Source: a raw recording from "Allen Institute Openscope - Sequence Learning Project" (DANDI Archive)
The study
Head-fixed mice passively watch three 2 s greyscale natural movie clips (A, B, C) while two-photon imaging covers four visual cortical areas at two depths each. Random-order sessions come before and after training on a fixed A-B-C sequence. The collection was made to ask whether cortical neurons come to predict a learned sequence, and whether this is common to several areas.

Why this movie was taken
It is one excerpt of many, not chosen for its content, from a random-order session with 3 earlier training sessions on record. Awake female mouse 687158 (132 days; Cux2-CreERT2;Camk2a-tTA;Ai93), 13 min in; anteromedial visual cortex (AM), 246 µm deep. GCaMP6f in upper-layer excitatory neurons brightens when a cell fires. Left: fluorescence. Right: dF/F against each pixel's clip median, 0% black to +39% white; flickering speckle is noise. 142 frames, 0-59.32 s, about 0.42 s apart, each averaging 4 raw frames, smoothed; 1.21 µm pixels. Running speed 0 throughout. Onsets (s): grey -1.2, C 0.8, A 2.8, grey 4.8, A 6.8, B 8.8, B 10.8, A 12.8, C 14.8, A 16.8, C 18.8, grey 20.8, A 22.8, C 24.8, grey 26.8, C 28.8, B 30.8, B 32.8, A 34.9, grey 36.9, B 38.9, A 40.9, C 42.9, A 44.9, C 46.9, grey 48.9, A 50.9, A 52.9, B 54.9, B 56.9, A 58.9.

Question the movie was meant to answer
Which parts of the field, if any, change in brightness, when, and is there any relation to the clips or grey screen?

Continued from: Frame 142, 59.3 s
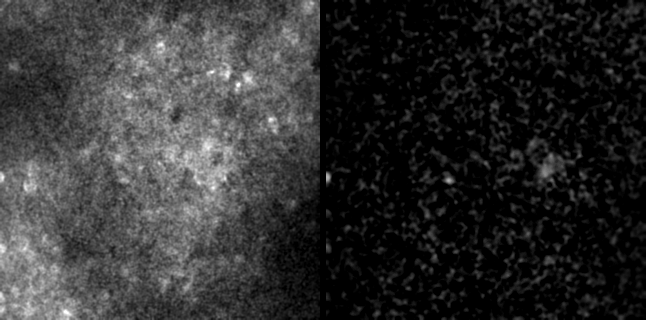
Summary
Layer 2/3 excitatory cells in AM report spiking through calcium: spikes admit calcium, GCaMP6f brightens, and the signal fades as calcium is cleared. In this mouse line most isolated single spikes go unseen at this scale (PMC8060029), so the flares are mainly bursts and a quiet field need not be silent. Firing was sparse and mostly brief, passing between scattered cells. Different somata peaked in turn in grey (5.5-6.7 s), early in A (7.2-7.6 s) and in the second B (11.4-12.6 s).

Looser groups of about five to eight sites rose in grey (5.5-5.9 s), early in C (29.4 s), in B (31.6 s), late in grey (38.7 s) and early in A (41.2 s), and mostly vanished within a step or two. At 53.9 s, in A, one soma fired so strongly that its dendrites lit up. A few cells stayed bright longer, including a soma at 32.0-34.1 s and an edge-cut source from 57.6 s. A late-B mid-field episode (58.1-58.5 s) was fading at 59.3 s, in A.

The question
The movie answers partly. It clearly shows what changes: scattered soma-sized sites, sources cut by the field's edge and, briefly, a mid-field haze, while the wider field moves only between about -3% and +6%. No reliable link to A, B, C or grey emerged: the number of active sites and the wider field's brightness were similar in all four. Repeats of a clip evoked slightly more similar patterns than different clips, but far less than in a V1 movie from another mouse in this dataset.

One soma fired 1.3-1.6 s into four of the first five A presentations (4.2, 14.3, 18.1, 24.4 s). It was silent in the next five and also fired in C at 19.8 and 25.7 s. Among more than 100 sites, such a run can arise by chance. A corner soma fired early in both of the first two C presentations that followed grey (1.3, 29.0 s), but not early in those that followed A. Many cells crossed stimuli: one edge-cut source was strong in C (15.6, 26.1 s) and B (40.0, 57.6 s), and the C-onset soma of 0.8 s fired again in B at 40.0 s. Few repeats cannot exclude selective cells or test learned prediction.

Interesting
1. Distant cells rose together more often than independent firing predicts, in every clip and in grey. These may be spontaneous network events, perhaps tied to arousal. Moderate confidence that they are real, low on cause. Test: detect events across the session against time-shuffled traces, with pupil size.

2. The late-A soma may hold a brief, variable response to one moment of A; in V1, movie clips evoke such episodes (PMC8397750). Low confidence. Test: average it over all A presentations in the session, split by preceding clip.

3. Mid-field haze and a thin, probably dendritic streak preceded compact sources (58.1-58.5 s) and outlasted them; a weaker haze came about 1.1 s into the first of these two B presentations (56.0 s). Local input may have recruited cells, or defocused cells glowed. Low confidence. Test: use full-rate frames, neighbouring depths and all B presentations.

4. The field lifted and dipped without stimulus changes (37.9-38.3 s). The lifts came when more cells fired, and the tissue's fine structure did not change with them, so neuropil activity, coherent over at least 200 µm in V1 (PMC5519560), is likelier than axial movement. Moderate confidence. Test: match frames to a local z-stack, or add a calcium-insensitive label.

